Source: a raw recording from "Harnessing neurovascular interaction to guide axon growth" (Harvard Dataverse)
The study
The authors grow microvessels from human brain endothelial cells (hCMEC/D3, unlabelled) and GFP-labelled human brain pericytes in collagen/hyaluronan gels, intended for spinal cord repair, and test their barrier function among other properties. No neurons or axons are described in this assay.

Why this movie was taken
It is one of several stage positions recorded in a dye assay of the vessel barrier, run with or without thrombin. Here the gel is high-hyaluronan, the culture static (read from the file name as grown without flow), and no thrombin is named. 4-kDa FITC-dextran is perfused through the gel, outside the vessels. GFP (bright cells) and dextran (diffuse) share one grey 488 nm channel; cells or lumens that exclude dye would look dark. Cells and dye are inferred from the paper, as is culture day 5. Single confocal plane, live, 39 frames, 92.7 s apart, 0 to 58.7 min; 0.82 µm per pixel. Time 0 is frame 1; perfusion onset and pump rate are unrecorded. Images are smoothed and shrunk, with one fixed contrast (gamma 0.7), and not registered, so gel or focus drift can move cells or take them out of the plane. Horizontal seams are artefacts. A field need not contain a lumen.

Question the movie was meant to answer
How does dextran fluorescence change over time in the gel and inside any vessel lumens?

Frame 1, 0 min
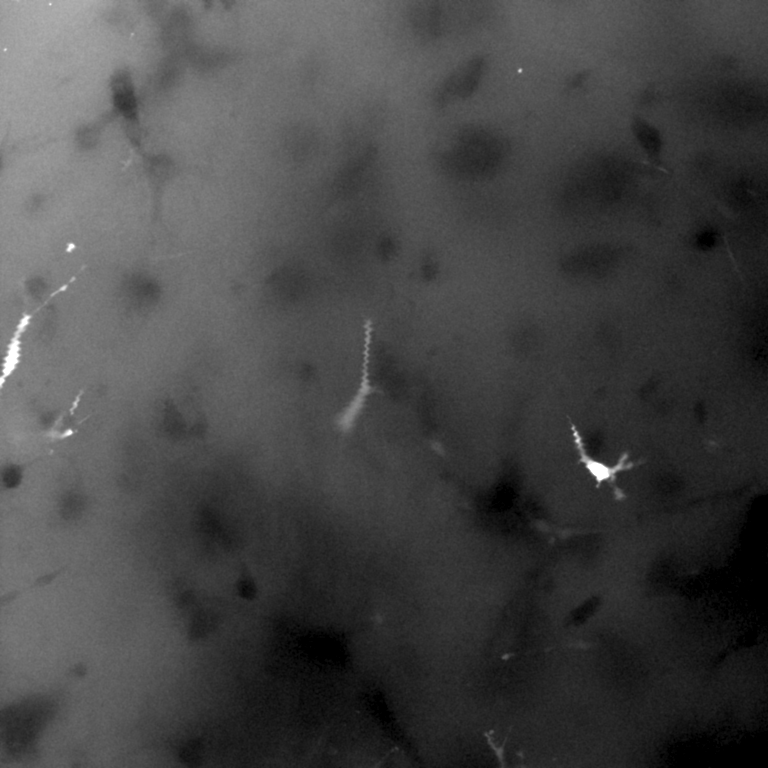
Human brain endothelial cells and GFP-labelled pericytes share a soft collagen/hyaluronan gel, where the endothelial cells can assemble into tubes and pericytes can settle against them. In brain capillaries, endothelial tight junctions restrict leakage between cells, and pericytes help maintain that barrier. The assay challenges it from outside: 4-kDa dextran, small enough to move readily through gel pores, is supplied around the cells, and a tight vessel should keep its lumen dark for longer than a leaky one.

Dextran has already entered this gel, since the matrix glows in a gradient that falls from the upper-left side toward the lower right, so time 0 is not a dye-free baseline. The dye probably arrives from the brighter side, though uneven illumination could contribute. Pericytes stand out as a few scattered cells with branched or elongated processes; their regular sawtooth edges are probably scan jitter, not spines. Rounded and spindle-shaped dark silhouettes are probably unlabelled endothelial cells excluding dye, some joined by thin extensions near the upper left, with blurred ones out of focus. No walled lumen is identifiable. The large dark area at the lower right could be gel the dye has not reached or a dye-excluding structure; later filling would help separate these.

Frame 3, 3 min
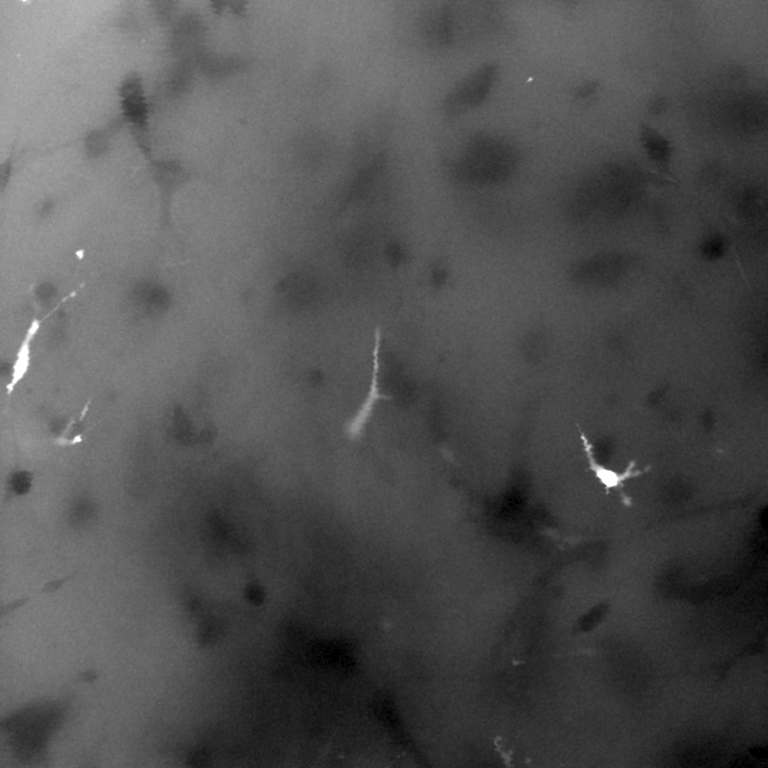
Dextran is still spreading through the gel: the matrix brightens modestly across the field, most tellingly at the lower right, where near-black gel has become grey. This supports the view that much of that dark area was matrix awaiting dye. A lobed silhouette there stays dark, so it may be cells or another structure that excludes dextran. The gradient keeps its direction, as expected if supply continues from the upper left. A 4-kDa dextran in a porous gel could diffuse roughly 200 µm in three minutes, so diffusion alone could explain the change, though perfusion may add flow.

The probable endothelial cells remain dark against the brightening matrix, consistent with intact membranes excluding dye. No lumen is evident, so this says nothing about junctional leakage. All cells move together by roughly 10 µm toward the lower right, which indicates gel or stage drift rather than migration. The pericytes' serrations worsen, then largely smooth out, confirming scan jitter; the cells otherwise keep their shapes.

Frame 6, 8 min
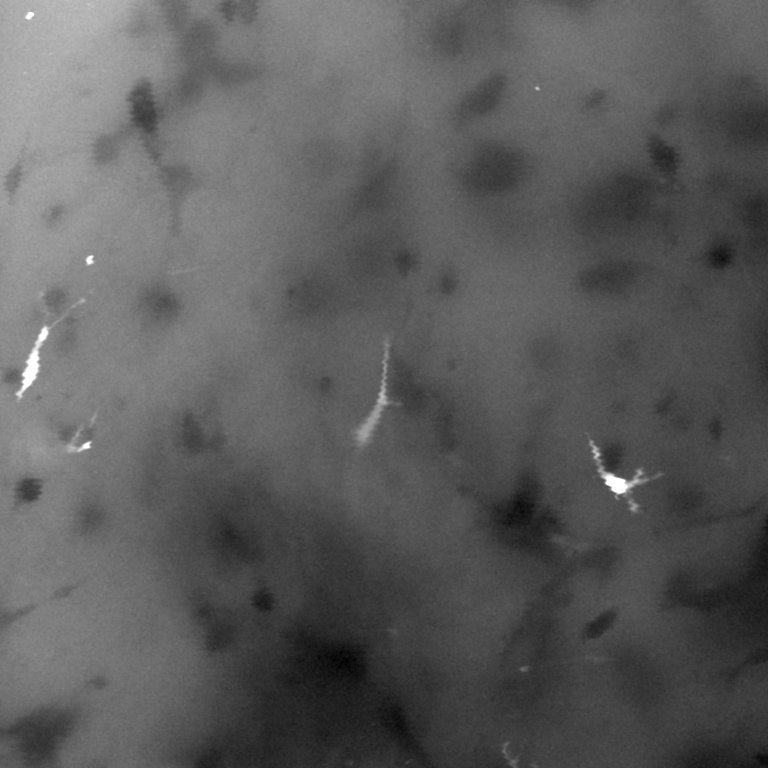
Dextran keeps loading the gel at a good pace, only a little slower than in the first minutes: the matrix brightens across the field, proportionally most in the dim gel at the lower right, so the slope from the upper left is flattening. Supply from the brighter side therefore probably still exceeds what the far gel has taken up, with uneven illumination perhaps adding to the slope. The dark zones at the lower centre and far right edge gain some signal too, but stay darker than their surroundings; they may be crowded, dye-excluding cells or slowly reached matrix.

The probable endothelial cells remain dark, including the chain near the upper left whose bodies are still joined by thin extensions. This fits continued exclusion by intact membranes; the grey over blurred cells is probably dye above or below them. The chain shows no enclosed lumen, so barrier function remains untested here. Pericytes keep their branching pattern and drift with their neighbours by another 10 µm or so. Some faint processes on the right fade, probably by leaving focus or because the brightening dextran around them masks weak GFP, rather than by retracting.

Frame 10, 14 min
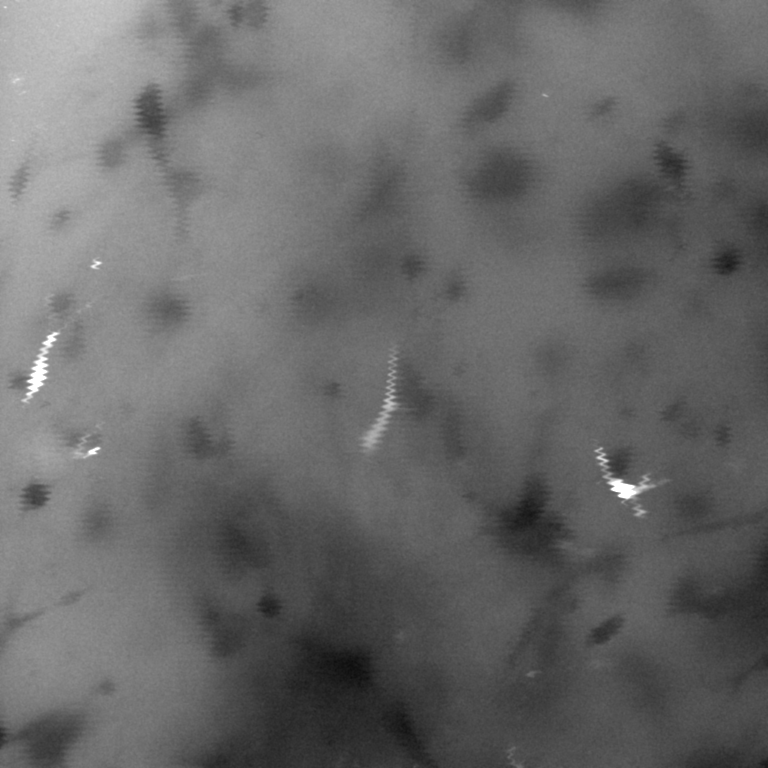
Dextran is still accumulating in the gel at a nearly undiminished pace: this interval adds about a fifth of all the brightening so far and is clear across the field. The slope from the upper left remains but grows shallower as the far gel catches up. In water, dextran of this size diffuses at about 130 to 150 µm²/s (PMC3821608), so crossing a field this wide would take roughly 25 minutes, longer if the gel slows it; a lasting gradient is expected without any barrier, though uneven illumination could also contribute. The broad lower-centre zone brightens along with nearby matrix but stays much darker. Dye should cross a region that size within several minutes, so dye-excluding cells, perhaps partly above or below the plane, now seem more likely there than unfilled gel.

The probable endothelial cells still exclude dextran, and none borders a recognisable lumen, so junctional leakage remains untested. The branched pericyte on the right stays beside a dark rounded cell as both drift together by less than 10 µm. They may be in contact, but one plane cannot show this. The zigzag now affecting dark cells as well as pericytes is scan jitter, so it says nothing about process remodelling.

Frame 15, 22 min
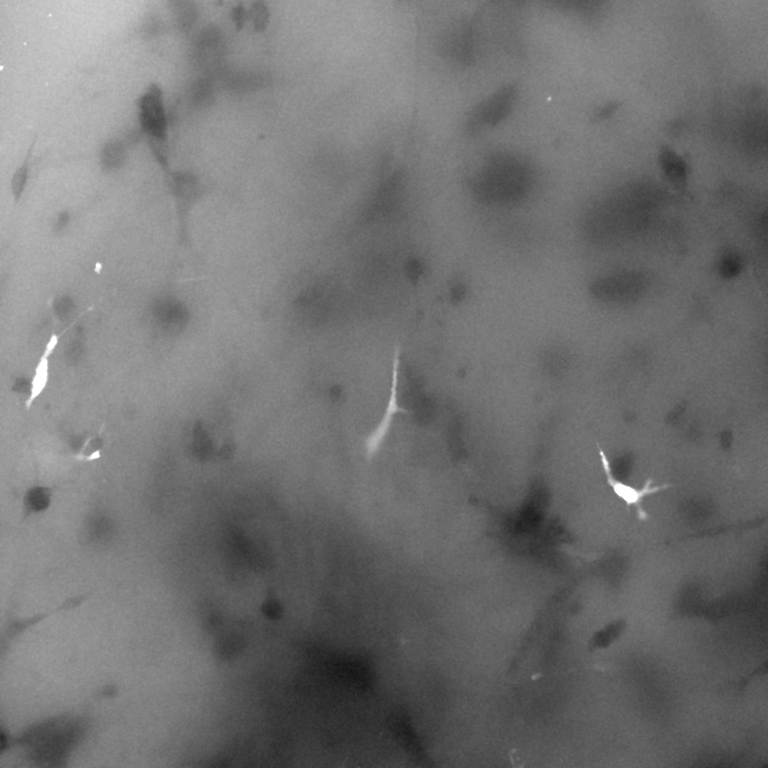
Dextran loading has slowed to a small, gradual brightening of the matrix, and the slope from the upper left remains. The broad lower-centre zone is still darker than its surroundings, which again fits dye-excluding material there or out of plane better than gel awaiting dye.

From 19 min the scan jitter is gone, so cell shapes can be read more reliably. The lobed silhouette left of the branched pericyte now appears as a dark core with tapering spikes, probably clustered endothelial cells with protrusions into the collagen. Such protrusions can precede tube formation in other gels, but none visibly lengthens here, and no lumen is enclosed. The branched pericyte has smooth, tapered processes and still abuts its dark neighbour. The central pericyte's short side branch points toward dark cells, though contact is unproven. These details were resolved, not newly grown.

Cells drift together by only about 4 µm and remain dark, so their membranes probably still exclude dextran. Junctional leakage remains untested.

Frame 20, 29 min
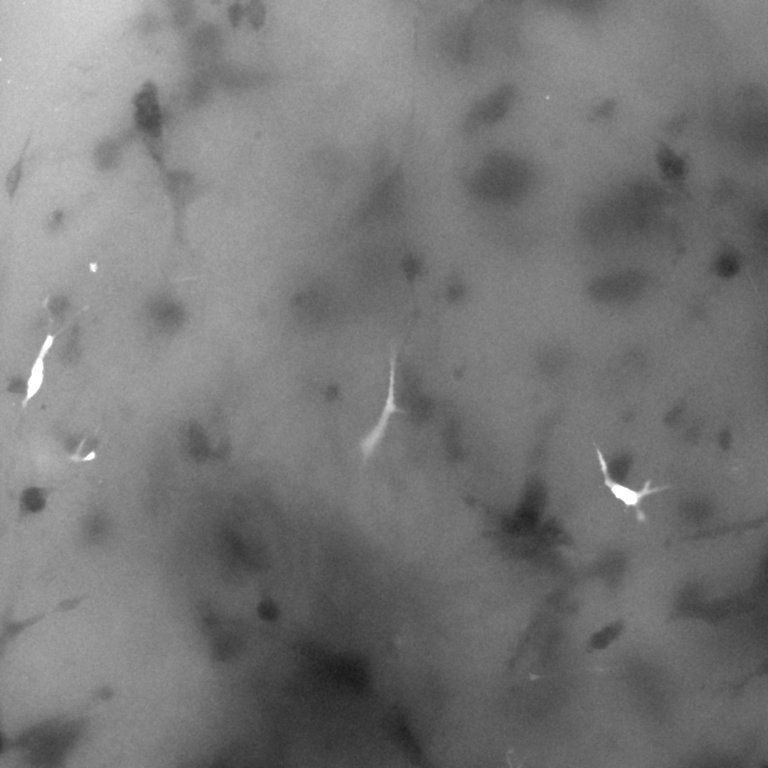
Dextran loading slows further but has not stopped. The gel nearest the upper-left corner is almost level, while dimmer gel toward the lower right still brightens clearly, so the slope is flattening as the far matrix catches up. The slope that remains could reflect steady supply on one side and loss on the other, or a fixed illumination difference. Small bright particles keep changing place in the upper-left corner while the cells stay put, so there may be moving fluid there, which would support that side as the source.

Pericytes and probable endothelial cells keep their arrangement but are displaced unevenly, about 3.5 µm leftward at the left edge and only 1.5 µm at the right, with slight vertical spreading. Rigid stage drift would not do this; the hydrated hyaluronan-rich gel may be swelling or deforming slightly. The left pericyte's thin oblique process fades, more likely by leaving focus or being masked by the brighter dextran around it than by retracting. The dark cells still exclude dye, and no lumen appears.

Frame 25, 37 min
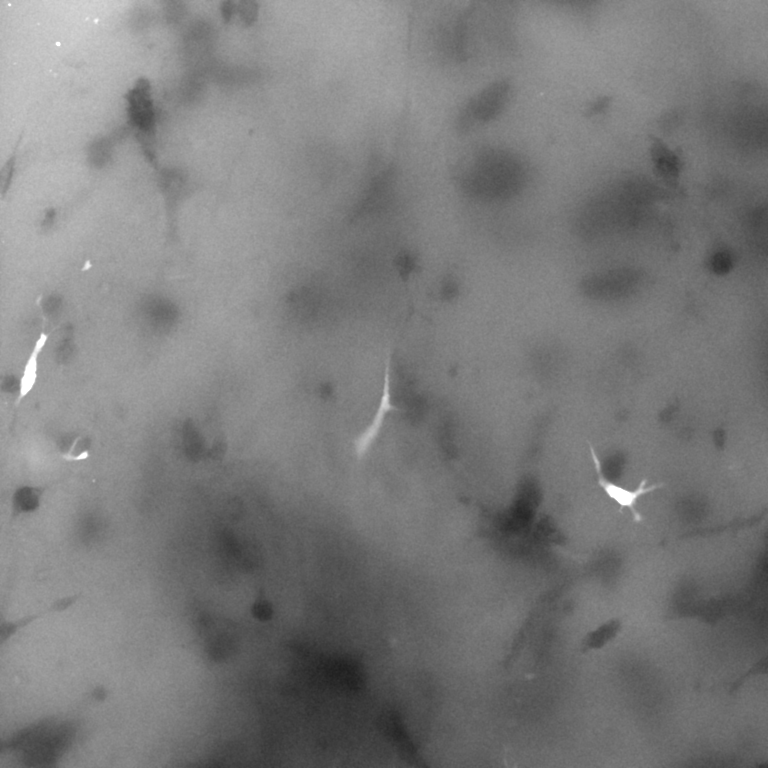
Dextran in the gel nears its plateau unevenly: the matrix near the upper-left corner has levelled off, while the lower right still brightens by about a tenth over these eight minutes, so the remaining slope keeps shrinking. Particles near that corner still change place between frames while nearby cells move only slightly, so fluid is probably still moving there. A steady balance of supply and loss, or uneven illumination, could hold the residual slope.

Cells shift left by roughly 4 to 6 µm, a little more on the left than on the right. Those nearer the top also move up by about 2.5 to 3 µm while the lowest hardly rise, so slight gel deformation probably continues on top of drift.

The left pericyte's oblique process fades almost to nothing, while a dark rounded cell at the lower left shows a short stalk more clearly. Both are more likely depth changes than retraction or growth. Probable endothelial cells still exclude dextran even near the plateau, consistent with intact membranes and little uptake, but with no lumen, junctional leakage remains untested.

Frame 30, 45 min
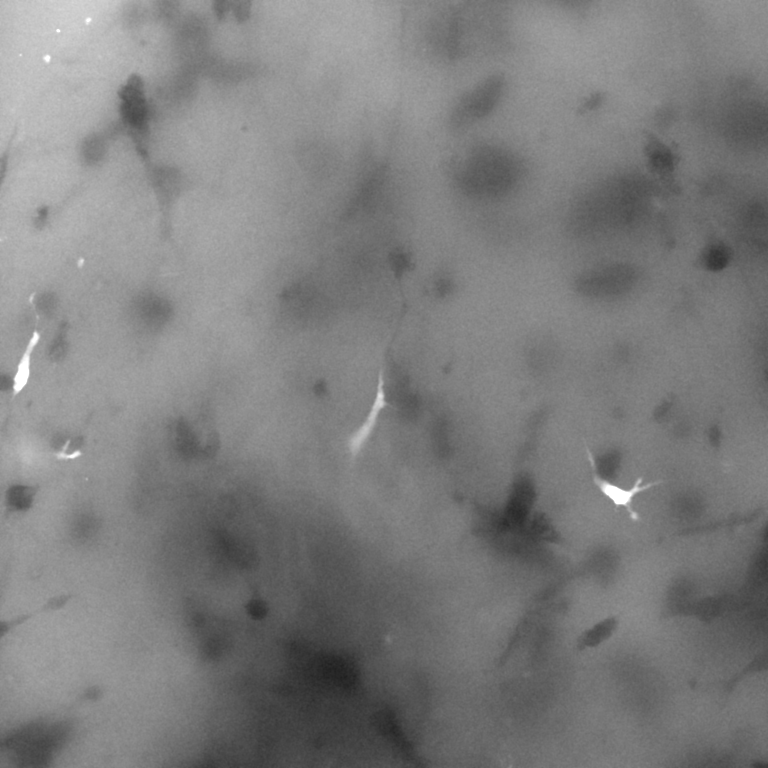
Dextran is at its plateau over most of the gel, with only the lower right still gaining a few per cent, and dark cells remain darker than the matrix without enclosing a recognisable lumen. The barrier therefore remains untested.

The clearest detail is a thin, dark process running from a small unlabelled cell toward the upper tip of the central pericyte. Its length, faintly traceable before, sharpens over several minutes without a visible advancing tip, while the pericyte's own tip fades, so both probably reflect changing depth rather than growth and retraction. The process may be an endothelial protrusion meeting the pericyte, or the pericyte's own thin continuation with GFP too weak to show against the dextran; contact and cell identity are unproven.

Other processes change in the same slow way. The left pericyte's oblique process disappears, and a separate beaded one beside a dark rounded cell becomes clearer. The small pericyte below it brightens at one end of its hook as a blurred glow beside it strengthens, and a faint dark line lies where its upper process used to shine. Gains and losses together favour a changing focal depth. Cells drift about 5 to 6 µm leftward on the left but 3 to 4 µm on the right, while upper cells rise more than lower ones, again favouring slight gel deformation superimposed on drift.

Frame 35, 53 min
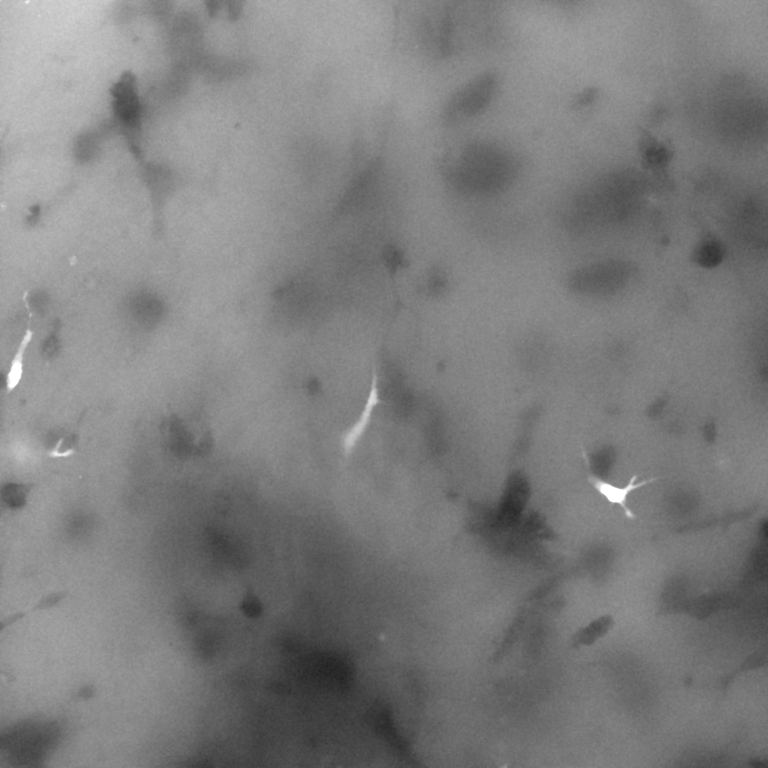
Dextran in the gel stays at its plateau: most of the matrix does not brighten further and may be marginally dimmer toward the upper left, too little to call washout. Few particles are visible near that corner at 53 min, but their number changes from frame to frame as they move or leave the plane, so fluid may still be moving there.

The thin dark process between the small unlabelled cell and the central pericyte becomes fainter and varies between frames, yet stays traceable. Because it does not shorten from one end, changing focus is more likely than retraction. The left pericyte's beaded process, which runs up beside a dark rounded cell, becomes clearer. This is a different process from the oblique one that faded earlier, which does not return, so whether that one retracted or left the plane stays open. The small pericyte below keeps its hooked shape.

Cells drift left by about 4 to 6 µm, again slightly more on the left than on the right, while upper cells rise more than lower ones; slight gel deformation on top of drift remains likely. The dark cells still exclude dextran, but none encloses a recognisable lumen, so the barrier remains untested.

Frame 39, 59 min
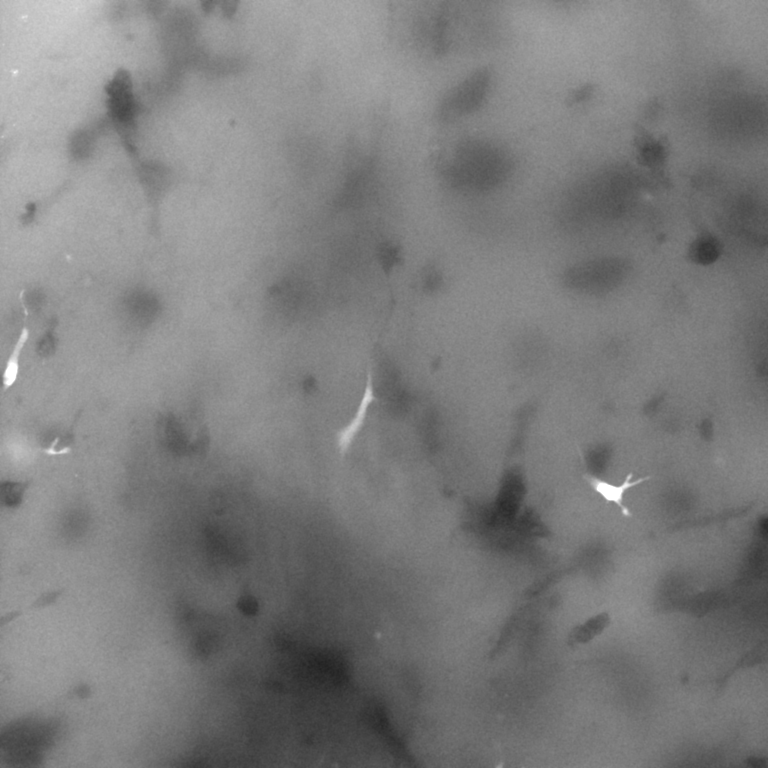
Dextran remains at its plateau to the end of the recording, with matrix brightness and the remaining slope from the upper left essentially unchanged. Bright particles are seen near that corner and change place between frames, so fluid is probably still moving there, though they do not prove that dye enters from that side.

The thin dark process between the small unlabelled cell and the central pericyte stays faintly traceable, varying between frames without shortening from one end, which again fits small focus changes. The left pericyte's oblique process does not return, while its beaded one stays visible. The branched pericyte's upper process is now faint, probably through depth change. Cells drift only about 3 to 5 µm leftward.

Over the hour, dextran reached about half its total gain by 12 to 14 min and about nine tenths by 34 min, then levelled off. The probable endothelial cells stayed darker than the matrix, and their silhouettes brightened only in step with it, consistent with intact membranes under out-of-plane dye and little uptake. Without a recognisable lumen, this field shows dextran transport through the gel but cannot measure the junctional barrier.

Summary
In this gel, 4-kDa dextran moves through the hydrated collagen/hyaluronan matrix around endothelial cells and pericytes, and intact cell membranes should keep it out. Dextran was already present at 0 min, brightest toward the upper left. Loading was fastest in the first minutes, when near-black matrix at the lower right turned grey, then slowed steadily: about half of the total gain was reached by 12 to 14 min and nine tenths by about 34 min. Gel near the upper-left corner levelled off by about 30 min, while the lower right kept gaining until about 50 min. The slope therefore flattened but never vanished; supply and loss may have balanced, although uneven illumination could contribute.

Probable endothelial cells, singly or in short chains and clusters, stayed darker than the matrix throughout, and none enclosed a recognisable lumen. Pericytes remained in place among them. The cells' shared motion, first toward the lower right and later leftward, reflects drift, with a consistent 1 to 2% spreading after 22 min that suggests slight gel deformation, not migration. Some processes faded while others came into view, so most such changes probably reflect depth; brightening dextran can also mask weak GFP.

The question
The movie answers this partly. Dextran in the gel rises and levels off: compare 0, 8 and 14 min for loading, 29 and 37 min for the approach to plateau, and 45 and 59 min for little further change. The starting dye-free level and arrival time are missing, so the full uptake curve is not available. Two other fields of the same condition show the same slope direction, and one was still brightening at 59 min, so the timing of this plateau is local.

For lumens the answer is not at all, because no frame shows a walled lumen whose interior could be followed. The dark silhouettes become greyer in step with the matrix, without a lag, and stop when it stops. Dye above or below them is the likeliest cause, but some uptake cannot be excluded. Their darkness says nothing about junctional leakage or a thrombin response.

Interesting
First, a thin dark process joins the line of the central pericyte's upper process, clearest at 45 min. Meanwhile the visible part of that pericyte process shortens by roughly 35 to 40 µm between 0 and 59 min. Early on, rising dextran probably masks its dim tip; later, its GFP signal itself falls. This could be endothelial–pericyte contact with pericyte retraction, or the dark line could be the pericyte's own GFP-poor continuation; focus change remains likelier than retraction. Confidence is low. Time-lapse z-stacks with an endothelial membrane label and a second pericyte label would decide.

Second, the lobed dark cluster beside the branched pericyte bears tapering spikes, legible once the scan jitter stops at about 19 min and not visibly lengthening afterwards. It may be endothelial cells that have sprouted or spread into collagen. The shape is clear, but its identity and activity are uncertain. CD31 and actin staining, with imaging over a day, would test this.

Third, the broad lower-centre zone stays much darker than the surrounding gel, although it brightens in step with it. It therefore does not look like gel still waiting for dye. It could be an out-of-plane cell aggregate, a dye-excluding vessel or unusually dense matrix. Exclusion seems moderately likely, its cause unknown. Z-stacks, nuclear and collagen/hyaluronan labels, and photobleaching recovery of dextran would separate these.

